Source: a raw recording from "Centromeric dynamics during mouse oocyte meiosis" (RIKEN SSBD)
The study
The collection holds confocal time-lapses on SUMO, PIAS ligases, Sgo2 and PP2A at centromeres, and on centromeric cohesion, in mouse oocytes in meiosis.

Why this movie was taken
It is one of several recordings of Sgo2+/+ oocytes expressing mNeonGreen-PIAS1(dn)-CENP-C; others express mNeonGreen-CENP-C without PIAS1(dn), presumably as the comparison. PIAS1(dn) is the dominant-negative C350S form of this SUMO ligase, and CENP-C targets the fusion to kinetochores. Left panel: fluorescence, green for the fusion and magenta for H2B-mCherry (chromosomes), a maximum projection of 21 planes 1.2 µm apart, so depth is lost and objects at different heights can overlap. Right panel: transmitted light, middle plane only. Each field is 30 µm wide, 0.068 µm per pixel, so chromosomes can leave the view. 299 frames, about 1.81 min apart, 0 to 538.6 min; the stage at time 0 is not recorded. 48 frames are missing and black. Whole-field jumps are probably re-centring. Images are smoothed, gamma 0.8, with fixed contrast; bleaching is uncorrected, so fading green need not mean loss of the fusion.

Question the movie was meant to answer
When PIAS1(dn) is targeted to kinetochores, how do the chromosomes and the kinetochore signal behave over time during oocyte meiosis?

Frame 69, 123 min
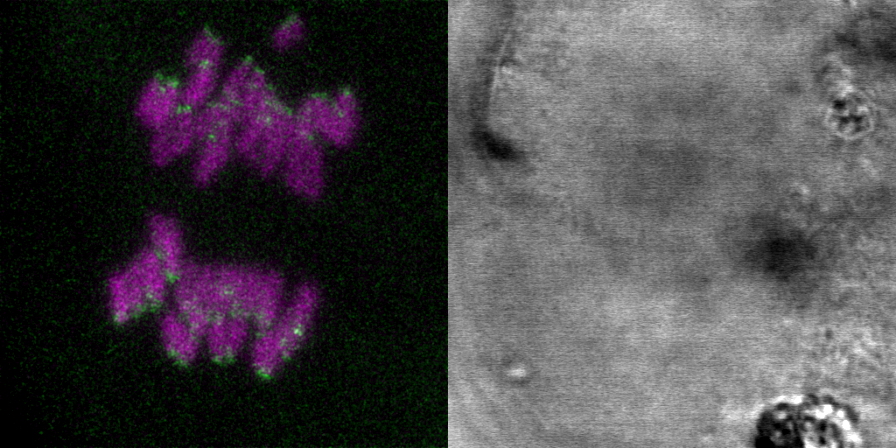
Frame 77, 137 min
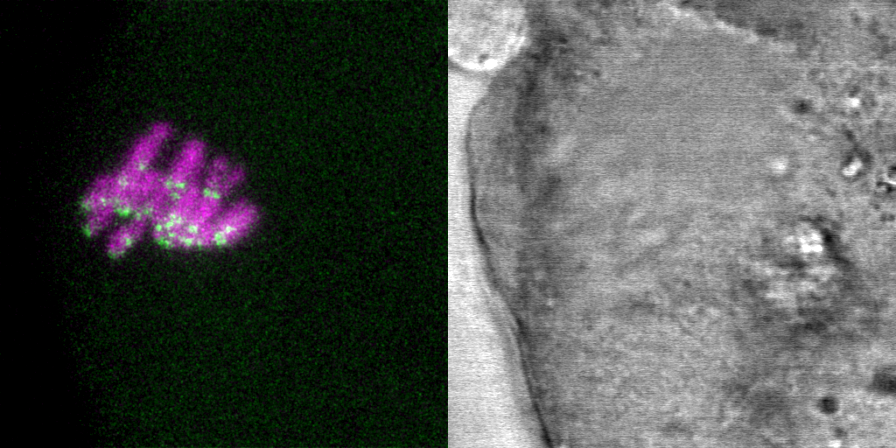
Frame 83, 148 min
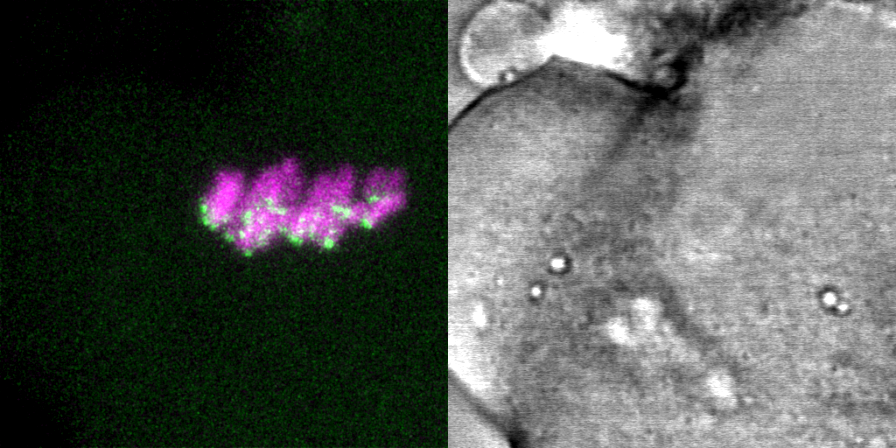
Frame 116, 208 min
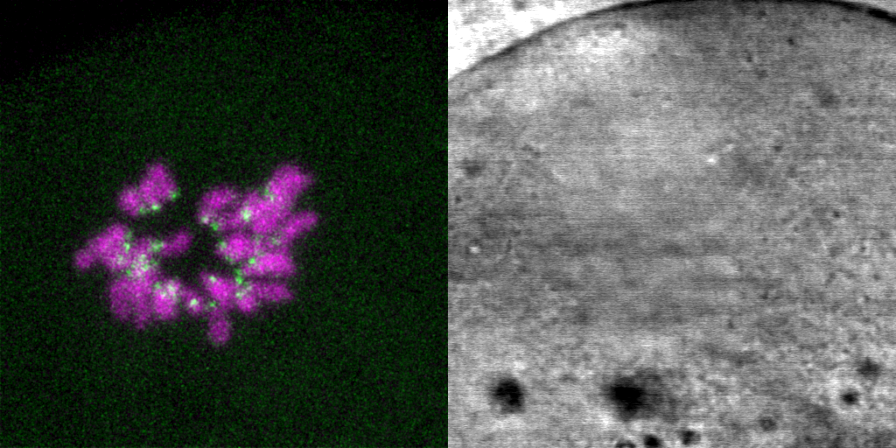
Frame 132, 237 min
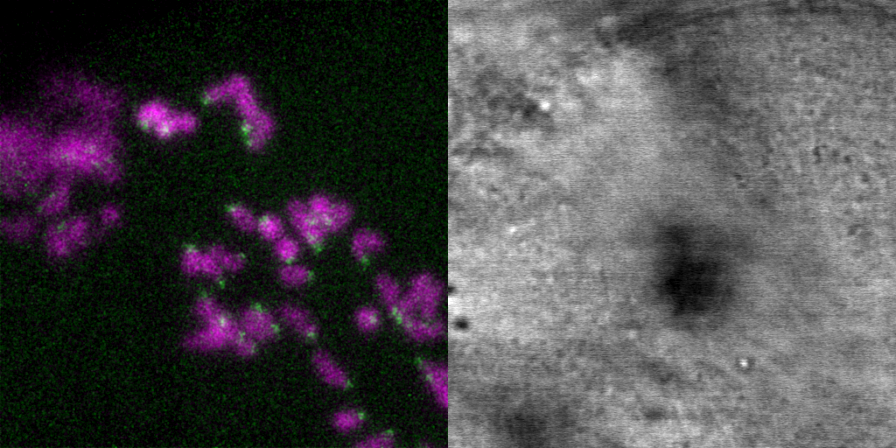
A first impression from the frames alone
Sister kinetochores stay as close pairs for over an hour after anaphase I, and single-focus rods appear only when the set scatters. Seen: close pairs of PIAS1(dn)-CENP-C foci, about 0.8 µm apart where resolved, from 137 to 208 min. From 231-237 min there are roughly 25 distinguishable rods, many with one terminal focus. Known: a normal anaphase I leaves 20 dyads, held together by Sgo2-PP2A-protected cohesin until anaphase II. Inference: cohesion did not fail in one step at anaphase I. It may have been left weak when protection was lost in late anaphase or interkinesis, and then given way when the meiosis II spindle began pulling. That would separate loss of protection from the visible parting of sisters. Overlap, V-shaped dyads counted twice, and rods from the other anaphase I set could all inflate the count.

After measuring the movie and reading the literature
Sister chromatids part well after first meiotic division
In two of two mouse eggs that could be followed with a blocked SUMO enzyme at their kinetochores, chromosomes stayed compact after the first division and were scattered as apparently separate sisters about one and a half to two hours later, which fits the enzyme's published role, although these files hold no control at that stage.

The tests that would settle this are missing: no control oocyte here reaches meiosis II, and there are no z-stacks, spindle or cohesin markers. The test of close pairing before scatter came out inconclusive.

A normal first meiotic division leaves the mouse egg with twenty dyads, each two sister chromatids joined at the centromere. Here kinetochores carry a dominant-negative form of the SUMO ligase PIAS1. The first reader saw close sister pairs for over an hour after anaphase I, and lone chromatids only on scattering.

The outline holds in 2 of 2 oocytes whose egg chromosomes could be followed past anaphase I. In this one anaphase starts at 119-121 min, the set opens into a ring at 195-217 min and scatters at 224-237 min. At 231 min foci are spaced at 1.17 µm, where tight pairs would give 0.69, and four isolated rods have one focus and half the projected area of two-focus bodies. In L5, spacing goes from about 0.7 µm at 136-146 min to about 1.2 at 157-163 min, roughly 85 min after anaphase. These rods are very probably separated sisters, but overlapping bodies and the other chromosome set prevent a count above twenty from being proven.

Three measurements go against the first account. In the compact set at 137-199 min, pairs cannot be told from chance; the same test does detect pairs in an open CENP-C anaphase, so crowding is the limit. One rod carries two foci 1.4-1.6 µm apart in 7 of 7 frames from 126 to 137 min, soon after anaphase onset. And one single-focus rod leaves at 208-211 min, before the scatter. Two go against mine: spacing returns to a pair-like 0.69 µm at 217 min, so general parting can be dated only from about 228-231 min, and several bodies still have two foci at scatter.

The preferred reading is that cohesion outlasts anaphase I onset and fails between the divisions. When it fails, and whether spindle pull completes it, is untested. Nor do these files show that PIAS1(dn) is the cause: both CENP-C movies end in meiosis I, L7 does not divide and L6 is unusable.

This is essentially published. The nearest paper opened, PMC12436617, cites Ding et al. 2018, the likely source, for SUMO and PIAS maintaining cohesion after anaphase I. Ding et al. itself could not be read. Only the rough delay to visible parting is left, and its meaning is not established.

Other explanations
Rivals overlap, so the figures do not sum to one.
1. Cohesion already gone at anaphase or telophase I, sisters held near one another by crowding: about 0.35. For: compact sets cannot be told from random; wide foci on one rod in 7 of 7 frames from 126 min. Against: spacing fits pairs at 217 min in L4 and at 136-146 min in L5.
2. Spindle pull breaks weakened cohesion: about 0.3. For: parting coincides with opening of the set. Against: one rod leaves at 208-211 min, before the scatter. Untested: no spindle label.
3. Normal dyads seen end-on, counted twice as V shapes, or mixed with the other set: about 0.1 as the whole explanation. For: V shapes, two-focus bodies and the other set are present. Against: single-focus rods of half the projected area, and recurrence in L5.
4. Expression of the fusion, or light damage, rather than SUMO loss: about 0.15. Not excluded, since both controls end in meiosis I.

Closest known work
Nearest paper opened: PMC12436617. Same: says the SUMO pathway and PIAS maintain pericentromeric cohesin after anaphase I (citing Ding et al. 2018), and reports single chromatids arising between the divisions. Differs: its own perturbation is uninhibited separase, not SUMO. Left as new: only a rough time of visible parting in two oocytes.

Ding et al. 2018 (no PMC id, not opened): likely source, same experiment.
PMC5612927 (opened): states that without Sgo2 sisters fall apart in anaphase I; an earlier failure.
PMC8629431 (opened, only passages on search words): normal meiosis I to II transition depends on centromeric REC8 cleavage; no SUMO.
PMC8013787 (abstract only): deprotection at meiosis II needs APC/C activity, not kinetochore tension; bears on the spindle-pull idea but concerns normal meiosis II.
PMC5454377 (abstract only): wider sister kinetochores and early separation in aged meiosis II oocytes; different cause.
PMC7617652 (opened): human SGO2 bridge loss makes pericentromeric cohesin vulnerable.

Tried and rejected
Pairing test against simulated pairs and random foci: valid in open sets, too weak in compact ones. Mutual-pair distances: affected by noise-split peaks and crowding, so not used as sister distances. Automatic body counts: merging leaves 20 against more undecided. CENP-C controls as stage-matched comparison: end in or just after anaphase I. L6 as replicate: small cell, abnormal anaphase. Projection effects: the maximum projection could make false pairs, hide one of two foci, or merge bodies; it is less likely to produce the persistent isolated rods after scatter. Black frames hide part of the ring opening.

